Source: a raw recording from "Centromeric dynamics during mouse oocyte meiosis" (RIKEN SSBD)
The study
A collection of confocal time-lapses of mouse oocytes in meiosis, covering SUMO, PIAS ligases, the protein Sgo2 and the phosphatase PP2A at centromeres, and centromeric cohesion. PIAS1 is a SUMO E3 ligase and CENP-C is a centromere protein, so the fusion was presumably designed to bring PIAS1 to centromeres; the record does not state this.

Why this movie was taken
It is one of several recordings of oocytes expressing mNeonGreen-PIAS1-CENP-C; others express mNeonGreen-CENP-C without PIAS1, presumably for comparison. Green is the fusion; magenta is H2B-mCherry (chromosomes). Single fluorescence panel, no transmitted light. Maximum projection of 10 planes 2.7 µm apart, so depth is lost and objects can overlap. 0.068 µm per pixel, field 30 µm. 45 frames, about 20.1 min apart, 0 to 882.5 min; 5 are missing and black. The stage at the first frame and any treatment times are not recorded. Whole-field jumps are probably re-centring on the chromosomes. Smoothed, gamma 0.8, fixed contrast per channel for this movie alone, bleaching uncorrected; a weak channel can show mostly background.
Question the movie was meant to answer (inferred): in an oocyte expressing this fusion, how do the chromosomes and the green signal behave over time?

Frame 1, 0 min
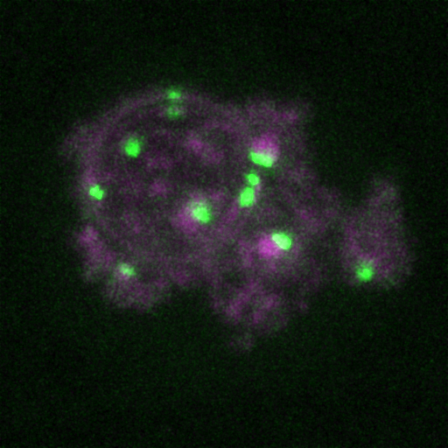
The cell is a mouse oocyte, and this frame fits prophase I arrest, with the nucleus (germinal vesicle) probably still intact. H2B-mCherry shows decondensed chromatin spread over about 24 µm, with no separate bivalents. Part of it curves around a dark region, probably the nucleolus. The fusion sits in about ten compact foci of unequal size, fewer than the 40 homologous centromeres of a mouse oocyte's 20 bivalents, so many centromeres are probably clustered, though projection can also merge them. Several foci abut dense H2B patches, probably chromocentres, where pericentromeric heterochromatin gathers because mouse centromeres lie near chromosome ends. The fusion's location therefore fits CENP-C targeting.

Normally, rising Cdk1 activity breaks down the nuclear envelope, chromosomes condense, and a spindle bi-orients the bivalents over several hours. Separase then cleaves arm cohesin so that homologues part, while Sgo2 and PP2A protect centromeric cohesin and keep sister chromatids joined until meiosis II. The first polar body forms and the egg arrests at metaphase II.

PIAS1 promotes SUMO transfer onto substrates. The experiment probably asks whether concentrating it at centromeres disturbs condensation, alignment, segregation or sister cohesion. Its SUMO activity is not visible here, and attributing any effect to PIAS1 needs the CENP-C-only comparison.

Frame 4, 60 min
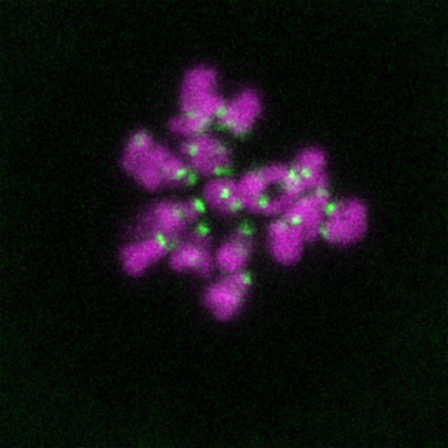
The oocyte has resumed meiosis: the nuclear envelope has probably broken down by 20 min, and by 60 min chromatin has condensed into short, thick bivalents. At 0 min a diffuse halo of the fusion surrounded the chromatin and faded outward over about 5 µm, as a soluble pool held in the nucleus would; by 20 min it has spread out evenly. At 20 min, H2B-mCherry marks distinct strands and a shell around a round, dark core, supporting the nucleolus reading. That shell is gone by 40 min, when the chromosomes have gathered, except one outlier; at 60 min the group spans about 17 µm. Nucleolar disassembly and Cdk1-driven condensin loading would explain the compaction, and early microtubules or actin could do the gathering.

The centromere clusters have come apart into over 20 smaller fusion foci, many at bivalent ends, strengthening the case for centromere targeting. Their dimming partly reflects this splitting; bleaching or fusion loss could add to it. Many foci face inward while arms point outward, as in early prometaphase of other mouse oocytes, when a microtubule ball forms. The fusion has not blocked condensation or declustering.

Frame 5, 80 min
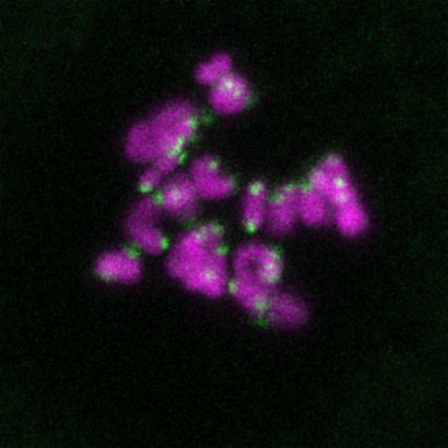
The bivalents are still in early prometaphase: they have been reshuffled but not aligned. The group remains loose, spanning about 18 µm, with no plate and a pair of chromosomes apart from the rest. Growing microtubules, pushing on arms and making transient contacts with kinetochores, would probably produce this movement, although 20-min sampling prevents tracking individual bivalents.

Near the centre, one rod-like bivalent carries a fusion focus at each end, about 2.5 µm apart. That fits homologous centromeres at opposite ends, joined through a chiasma and arm cohesin, but it does not prove bi-orientation; in other mouse oocytes, stable attachments form hours later. A ring of H2B could be a bivalent with two chiasmata or just overlap.

Centromeres no longer share such a clear inward orientation: foci on the left still face the centre, but others sit along outer edges. The fusion still marks centromeres, though many foci look fainter and blurrier, possibly from defocus, movement, bleaching or fusion loss.

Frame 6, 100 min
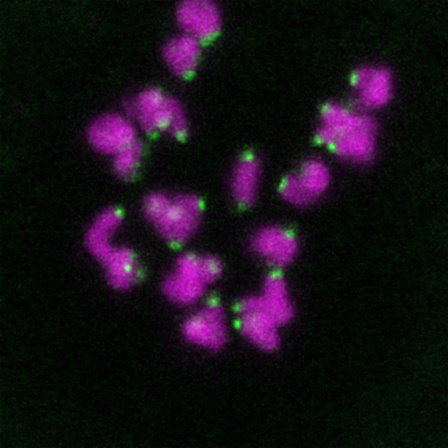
The bivalents are spreading apart and turning their centromeres inward again, without forming a plate. H2B-mCherry now resolves more separate chromosomes around a sparsely occupied interior. The group extends at least 23 µm, up from about 18, with one chromosome cut off by the field edge. Many fusion foci face this interior while arms point outward. In other mouse oocytes, bivalents move to the surface of an expanding microtubule ball, then form a prometaphase belt. A similar process is likely here, with motors pushing arms outward, but microtubules are unlabelled and projection could mimic a hollow arrangement.

A rod-like bivalent in the interior, probably the one seen at 80 min, still carries a focus at each end, now about 3.3 µm apart instead of 2.5. Pulling on both kinetochores could stretch it, but a change in tilt would look the same.

Many foci are crisper, so their blur at 80 min was probably defocus or movement rather than fusion loss.

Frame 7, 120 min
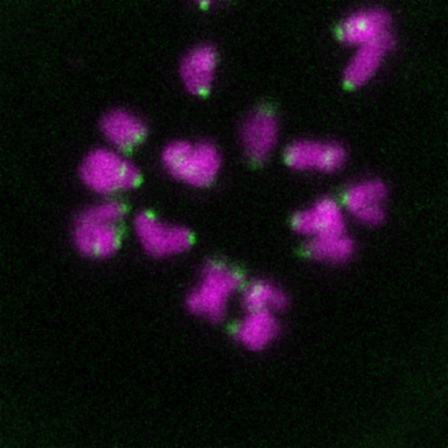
The bivalents have cleared the interior and now form an open ring, which fits the prometaphase belt described in other mouse oocytes. A chromosome-free space about 6 to 7 µm wide is surrounded by bivalents whose fusion foci mostly face it, with many arms pointing outward. A growing, still unlabelled microtubule mass probably fills this space, with motors pushing arms outward while kinetochores face the microtubules.

I correct my 100 min caution: projection can hide a hollow but not create one. If the bivalents coated a whole sphere, those above and below should fill the centre, so a belt seen roughly end-on is more likely, unless some lie outside the imaged depth.

The rod-like bivalent, if it is the same one, has joined the rim. Its foci are about 3.8 µm apart but blurred, so defocus or tilt could explain the increase. An L-shaped bivalent carries a focus at each end, showing that homologues remain joined. The ring is incomplete, with outliers and one chromosome mostly out of view.

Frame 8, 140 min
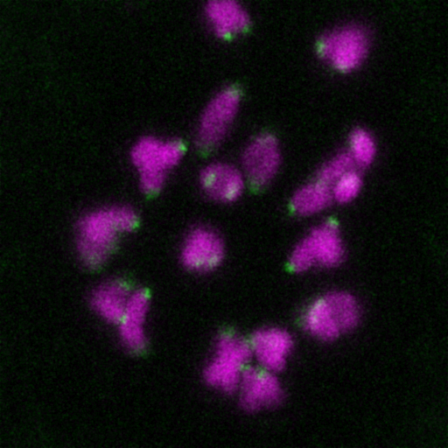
The prometaphase ring is widening, which suggests the microtubule mass inside is still growing and carrying bivalents outward, although microtubules remain unlabelled. The gap between bivalents on opposite flanks has grown from about 6–7 to 9–10 µm, and bivalents along the rim are more spread out.

Several rim bivalents are bent, with a fusion focus at each of two inward or sideways tips, roughly 4 µm apart, and the rest of the chromatin bulging outward. This fits homologues still joined by chiasmata, with kinetochores resting against microtubules and arms pushed out, probably by chromokinesins. It does not show bi-orientation, because no common spindle axis or plate has appeared.

A rounded bivalent with two foci now projects inside the ring. It may lie above or below the microtubule mass, so my 120 min preference for a simple end-on belt is weaker: a sparsely covered ball is also possible.

The fusion remains at centromeres. The two bivalents beyond the ring have not joined it.

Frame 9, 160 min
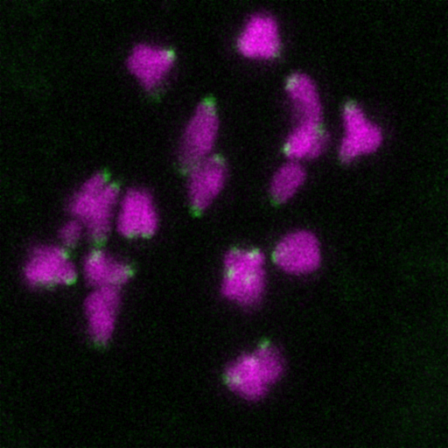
The bivalents have rearranged over a probably ball-like microtubule mass without forming a plate, and some may be starting to share an axis. The open ring has broken up: several bivalents crowd along one flank, others cross the former interior, and the group still spans about 26 µm. This favours the sparsely covered ball over a simple end-on belt.

Several elongated bivalents, including two in the interior, now lie roughly parallel with a fusion focus at each end, about 4–5 µm apart. Early spindle bipolarisation could orient them, with pulling from both ends resisted by chiasmata and arm cohesin. My 140 min denial of a common axis was too firm, since several bivalents already leaned similarly. Others still lie crosswise or carry both foci on one side, so general bi-orientation is not shown.

One blocky H2B mass carries four foci, more likely two overlapping bivalents than separated sister centromeres. No homologue separation is evident.

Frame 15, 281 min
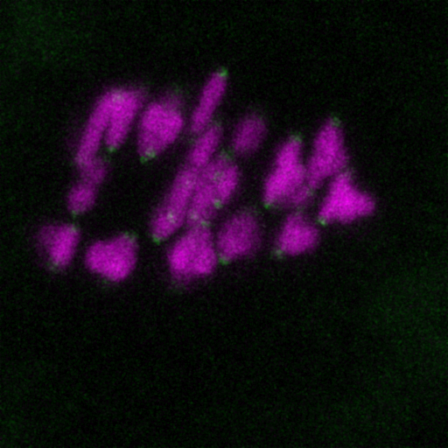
The bivalents have drawn together into a loose band and many now share an axis, which fits a bipolar spindle having formed, although it is unlabelled. The scattered group, about 26 µm long at 160 min, now measures roughly 23 by 14 µm, with the band lying across the shared axis. The missing frames hide how quickly this happened.

Many bivalents are elongated and nearly parallel. One carries fusion foci at opposite ends, about 5 µm apart, as expected if kinetochores are pulled toward opposite poles while chiasmata and arm cohesin resist. This strengthens the 160 min hint of bipolarisation. Several compact bivalents at the edges lack that stretch, and the band is too deep for a metaphase plate, so congression looks incomplete. The long central chain is more likely overlapping bivalents than separating homologues.

Fusion foci are fainter while H2B-mCherry stays strong; mNeonGreen bleaching, defocus or fusion loss could explain this. The surviving foci still sit at centromeric ends.

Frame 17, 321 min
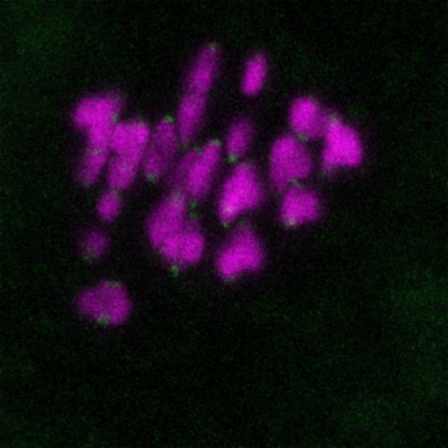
The bivalents remain unaligned: rather than tightening into a plate, they have spread along their shared axis. The group lengthens along that axis from about 17 µm at 301 min to 20 µm, while its width stays at 19–20 µm. Part of this comes from one bivalent that sat at the band's edge at 281 min and has now drifted 2–3 µm clear of the others; without it, the rest still lengthen from about 13 to 16 µm. A bipolar spindle remains likely, because many bivalents stay roughly parallel, but kinetochore attachments are probably still unstable or unevenly pulled. The stray bivalent carries two faint fusion foci about 2.6 µm apart, a spacing that suggests little stretch. One long rod near the edge, about 6.5 µm, has a slight waist and faint fusion foci at its ends, as a bivalent stretched against its chiasma would, though two end-to-end chromosomes could look the same.

Several small H2B bodies now lie apart. Two are in line, and the inner one has its visible focus facing away from the other; they could be separated homologues, or small bivalents partly outside the imaged depth. There is no synchronous separation, so this is not anaphase. Whether PIAS1 targeting hinders alignment needs the CENP-C-only comparison.

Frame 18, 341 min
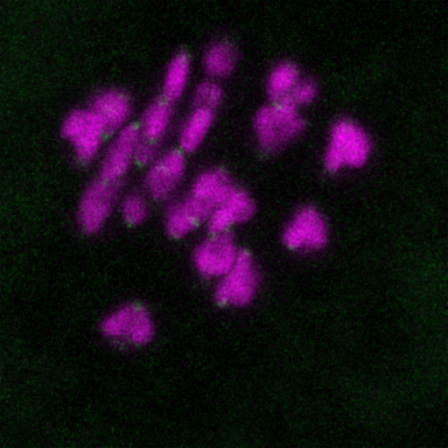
The bivalents are still not congressing, and one has moved off the end of the spindle axis. That bivalent now lies about 4.5 µm from its nearest neighbour, beyond one end of the rods' shared axis and so probably near a pole, where stronger pulling from that pole or weak arm-pushing could hold it. It accounts for the group's overall length of about 21 µm; the others still span only about 16–17 µm along the axis and 19 µm across it. A gap has also opened between the central cluster and the far flank. Bivalents on one flank lie in parallel, slender, end-to-end rows, some with faint fusion foci at both tips, about 3–3.6 µm apart. This fits homologues held by chiasmata and pulled along one spindle axis, but at different positions along it, as if poleward pulling and arm-pushing forces were not centring them. Those on the other flank remain compact, often with one visible focus at a pointed corner, so their attachments may be monopolar or weak, though the second kinetochore could be hidden.

The in-line bodies from 321 min cannot be followed confidently. Foci at junctions within the rows favour neighbouring bivalents touching end to end, so separated homologues remain unproven; the long rod at 321 min may also have been two bivalents. No coordinated segregation is visible.

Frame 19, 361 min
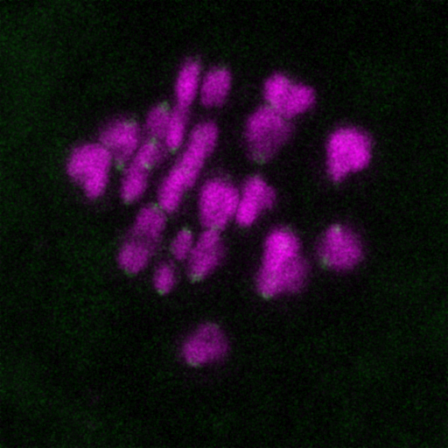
The bivalents are being pulled along a shared axis but still not centred. The central clump has opened into staggered rods, many of them parallel, while the group still spans about 20–21 µm and has no plate. Bivalents on the far flank stay compact, so attachment probably still varies from one to the next.

A two-lobed bivalent carries faint fusion foci at its opposite tips, about 4.8 µm apart, with a waist between. This fits kinetochores pulled toward opposite poles while a chiasma and arm cohesin hold the homologues. A smooth rod nearly 7 µm long could be another stretched bivalent or two touching end to end, since its foci are unclear.

Nearby, two small H2B bodies lie in line with foci on their outward ends, about 4.4 µm apart. This makes a separated homologue pair more plausible than at 341 min, although a thin chromatin link could be too dim to see. The lack of a group-wide split still argues against anaphase.

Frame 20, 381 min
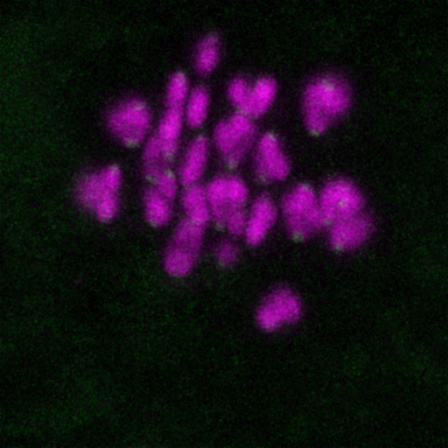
The bivalents have turned together, as if held on one shared structure, but still have not congressed. The rods' common axis swings by roughly 15°, and the outlier and both flanks shift the same way; a rotating spindle or the whole oocyte rolling would each explain it. The group still spans about 20 µm, with bivalents staggered along the axis.

Several compact bivalents on the far flank now show two fusion foci, about 3.3 µm apart and nearly parallel to the rods. This weakens my 341 min suggestion of monopolar attachment: many may be bi-oriented but less stretched, though kinetochore fibres are unlabelled.

The smooth 7 µm rod from 361 min probably corresponds to two segments with a narrow junction, favouring two end-to-end chromosomes. The small in-line pair probably persists, and a second one has appeared with a clear gap. These could be separated homologues, or chromosomes rotated into view. Most bivalents remain intact, so this is not anaphase.

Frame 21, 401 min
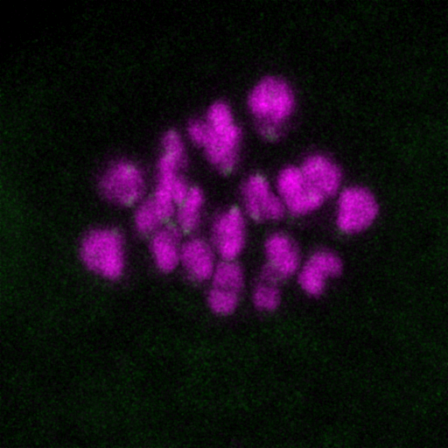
The stray bivalent has rejoined the others, a partial congression, but the set still forms no plate. Its return explains why the whole group shortens along the shared axis from about 18–20 to 16 µm: the other bivalents already spanned about 16 µm and still do, and the width stays about 20 µm. Rebalanced pulling on its kinetochores and pushing on its arms could bring it back. The rods have again swung by a modest angle, so a spindle or oocyte turning in depth could also have moved it in projection.

The oocyte's edge, seen as the limit of the fusion's faint cytoplasmic haze, has entered the field for the first time, about 6 µm from the nearest bivalent. The spindle has probably approached the cortex, as it must for a small polar body to form.

Several bivalents still carry faint fusion foci at opposite ends. Their spacing, about 2–2.7 µm in two clear cases, is modest, so weak tension or tilt is possible. Others show one focus or none, so uneven attachment remains only a possibility.

The clearly gapped small pairs seen at 381 min are no longer recognisable, which weakens the case that they were separated homologues. With most bivalents intact and no coordinated split, anaphase has not begun.

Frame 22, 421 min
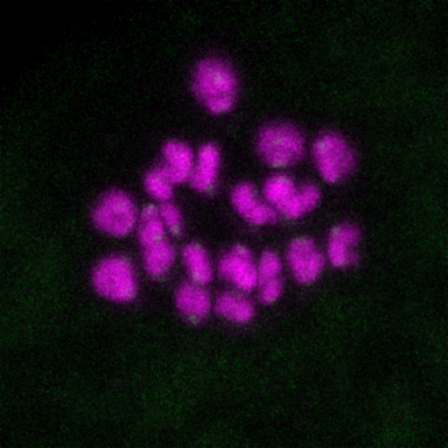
The bivalents have rearranged again without forming a plate, so the partial congression I suggested at 401 min has not progressed. Apart from one bivalent isolated by a gap of about 2 µm, the group spans roughly 18 by 14 µm, with bivalents around an irregular, chromosome-poor interior. Unstable kinetochore attachments and unequal pulling could keep reshuffling them, but a tilting spindle or rolling oocyte could contribute.

Many bivalents look short or rounded, and the rods are less uniformly parallel; bent bodies near the interior lie across the former axis. This may mean weaker tension across homologues, or an axis now tilted in depth.

I can distinguish about 20 H2B bodies, close to the 20 bivalents expected. Overlap makes the count approximate, but it favours mostly intact bivalents and further weakens the case for early homologue separation. Faint fusion foci persist at some tips, too weak to judge bi-orientation across the group. Anaphase has not begun.

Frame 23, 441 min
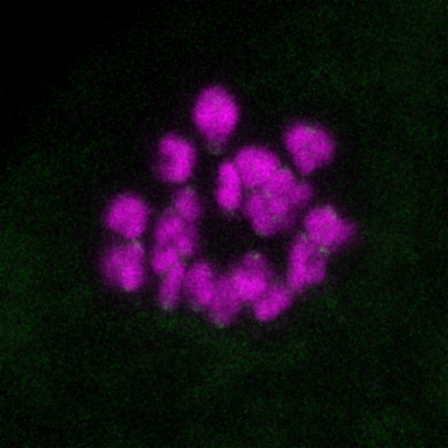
The bivalents have gathered more tightly around a chromosome-poor core but still form no plate. The bivalent isolated at 421 min has moved about 2 µm toward the group, bringing the whole set to roughly 17 by 16 µm. It is now teardrop-shaped, with a faint fusion focus at its inward-pointing tip, and a neighbour also tapers inward. Microtubules pulling on the leading kinetochore, with the arms trailing, would explain this shape and movement, although one visible focus cannot show whether the other kinetochore is attached. The oocyte's edge remains within about 4–6 µm of the nearest bivalent, so the spindle is probably close to the cortex.

The core could be a spindle seen partly end-on, which would shorten the bivalents in projection. A purely end-on view is unlikely, because some foci still sit at outer tips. Bodies overlap more, so counting is less reliable, but no coordinated split is visible.

Condensation began about 400 min ago. At a comparable time, two oocytes of this dataset expressing CENP-C without PIAS1 had gathered their bivalents to about 8–11 µm along the spindle axis, against about 13–15 µm here between 401 and 441 min. Congression therefore looks slow or incomplete, but tilt could contribute and so few cells cannot prove a PIAS1 effect.

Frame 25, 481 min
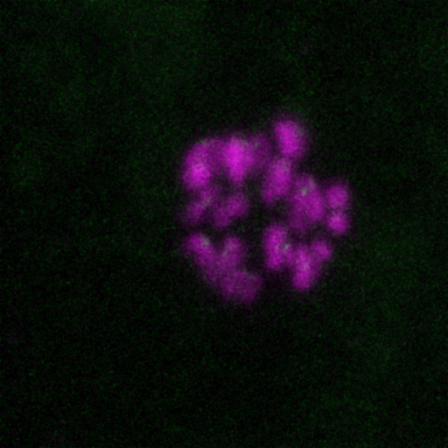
The homologues have very probably separated: anaphase I began between 441 and 461 min, and by 481 min one of the two sets has left the imaged volume. At 461 min, roughly 30 smaller H2B bodies replace the approximately 20 thick bivalents, while total H2B-mCherry signal and the group's length, about 17 µm, are close to those of the full set. By 481 min, total signal and chromatin area have both fallen by half, in a group about 12 by 11 µm, with no chromatin at the field's edge. The bodies that remain are about as bright as before, so defocus alone would not explain the loss, whereas the departure of one homologue set would. Separase cleaving arm cohesin would release the chiasmata. The spindle probably pointed partly through the imaged depth, so the sets first overlapped; the poleward movement itself was not caught.

At 461 min the oocyte's edge lies only about 4–5 µm from the nearest chromosomes, so the spindle had reached the cortex, where one set can be extruded.

This weakens my 421–441 min reading of failed congression: the ring may have been an aligned plate seen nearly end-on. About 30 faint fusion foci at 461 min and 18 at 481 min, close to one per body, fit dyads with sister centromeres still together, although the foci are too dim to resolve sisters. The fusion has not blocked homologue separation.

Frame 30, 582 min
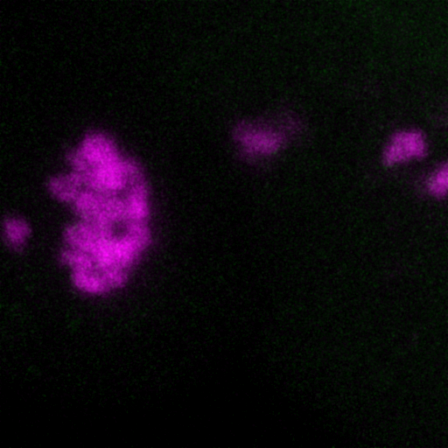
The oocyte has divided: one homologue set remains in the egg and the other has probably gone into the first polar body. At 582 min the fusion's faint cytoplasmic haze outlines two rounded cell bodies meeting at a cleft. A dense H2B mass, about 7 by 11 µm, lies in the dimmer body with one small H2B body beside it, and a few chromosomes 10–20 µm away lie in the brighter one, probably the ooplasm.

The set visible from 501 min lay in cytoplasm with the brighter haze, so it was probably the egg's. It clumps to about 7 by 10 µm and stays compact at 521 min, as a telophase set would, then loosens into some 12–14 short rods and two-lobed bodies scattered over about 15 µm by 562 min, inside a round zone of paler haze. This fits dyads spreading on a forming meiosis II spindle that excludes cytoplasmic material. In another oocyte of this dataset, expressing CENP-C without PIAS1, the egg's dyads also clumped and then scattered while the polar body's chromosomes stayed compact. The scatter alone therefore does not indicate missegregation. By 582 min the view has shifted toward the polar body, leaving most egg dyads outside the field.

Weak fusion patches remain on the egg's dyads at 562 min, while the polar body's mass carries only a trace; depth, bleaching or fusion loss could explain the difference. Sister cohesion cannot be judged from them.

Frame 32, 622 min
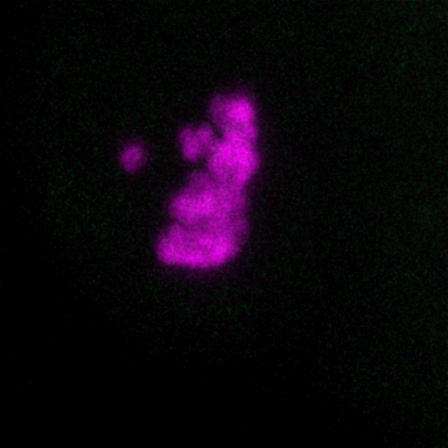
The chromosomes now in view are probably those of the first polar body, and they stay condensed with no sign of decondensation about 2–3 h after anaphase I. The fusion's faint haze outlines a rounded cell of about 15–16 µm radius around the H2B mass, far smaller than a whole mouse oocyte at about 35–40 µm, with brighter ooplasm beside it. The mass narrows from about 7 µm to 6 µm at 602 min, becoming C-shaped with one smooth face and lobes opposite. By 622 min it is about 12 µm long, with one arm only 3 µm thick. A plate-like shape seen side-on could form on a leftover or rudimentary spindle, but clumped chromatin that has simply rotated would look similar.

One small body, about 1.8 µm across, stays roughly 6 µm from the mass centre within the same cell, and a two-lobed body sits at the mass's edge. They could be dyads; the small one could also be a single chromatid, but no fusion foci resolve sister centromeres.

The egg's dyads are no longer visible, so whether they aligned on a meiosis II spindle cannot be judged from here.

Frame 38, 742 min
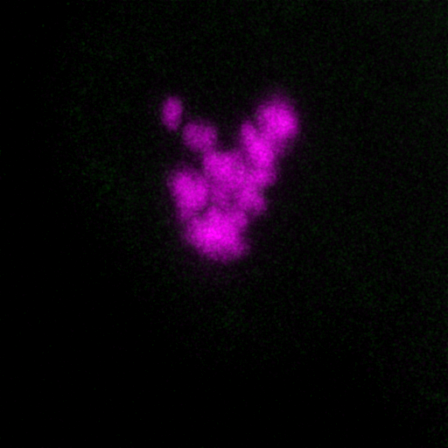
The polar body's chromosomes stay condensed and, after one rearrangement, become almost still. Between 642 and 682 min the mass opens from a C-shaped bar into a Y-shaped cluster about 12 by 9 µm, which could be chromosomes shifting in the small cell or the clump turning in depth. From 682 to 742 min its lobes keep their arrangement, apart from slight closing of a central gap, unlike the constant reshuffling in meiosis I. The haze that marks this cell still ends about 4 µm from the chromatin and brightens on the other side toward the ooplasm, which supports the polar-body reading. Polar bodies in mammalian oocytes degenerate (PMC9656630), and chromatin without active spindle forces would be this static.

In the egg itself, Emi2 would normally hold the APC/C in check at metaphase II until fertilisation (PMC9656630), but its chromosomes are outside the field, so arrest cannot be judged.

The small body remains about 6 µm from the cluster's centre, and the formerly two-lobed body now lies between them. No second division of this set is visible, and without detectable fusion foci its sister-centromere cohesion cannot be judged.

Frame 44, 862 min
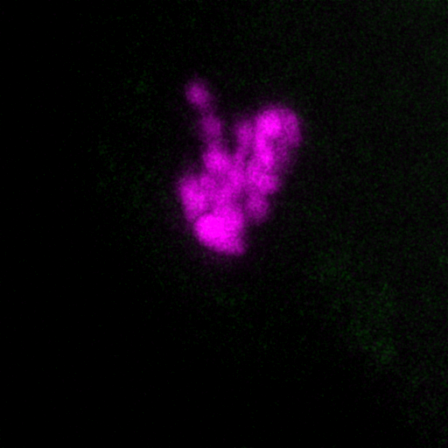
The polar body's chromosomes remain condensed and undivided, with little sign of active spindle forces. The H2B-mCherry cluster keeps its main lobes and tightens only slightly, to about 8 by 10 µm, without splitting into two sets. It still lies in the dimmer cell, so it says nothing about whether the egg has aligned its dyads at metaphase II.

The clearest change is slow. The body between the cluster and the small outlier becomes narrower and dimmer, so that by about 802 min the three look joined in a chain. The chain then leans toward the opposite arm, about 15–20° from its 742 min direction, while the outlier stays roughly 6 µm from the cluster's centre. Residual microtubules could pull it, but a turn of the small cell in depth would look the same. Touching dyads or a stretched chromosome would also look alike.

The faint, diffuse green signal away from the chromosomes is the fusion's haze in the neighbouring ooplasm, or cytoplasmic autofluorescence. The cluster itself carries no centromeric foci, so sister cohesion still cannot be judged.

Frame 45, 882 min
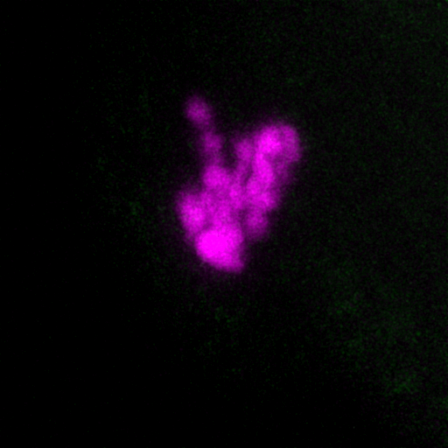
The polar body's chromosomes stay condensed and undivided to the end of the recording. The whole H2B-mCherry cluster shifts by about 1.1 µm while its lobes, and the chain leading to the small outlier, keep their arrangement. The cell or stage probably moved, because microtubules shifting individual chromosomes would have changed their spacing. The chain's lean, seen up to 862 min, has paused, at least over this interval.

About 420–440 min after anaphase I began, this set shows no plate, decondensation or second split, as expected of an inactive or degenerating polar body. The egg's own chromosomes have been outside the field since about 602 min, so its metaphase II arrest is not recorded.

Across the movie, this oocyte condensed its bivalents, was slow to gather them, or appeared to be, then brought the spindle to the cortex, separated homologues and probably extruded a first polar body. Fusion foci faded from its centromeres much more than in the CENP-C-only oocytes of this dataset, which favours fusion loss in addition to bleaching. Sister cohesion cannot be judged, and single oocytes cannot establish a PIAS1 effect.

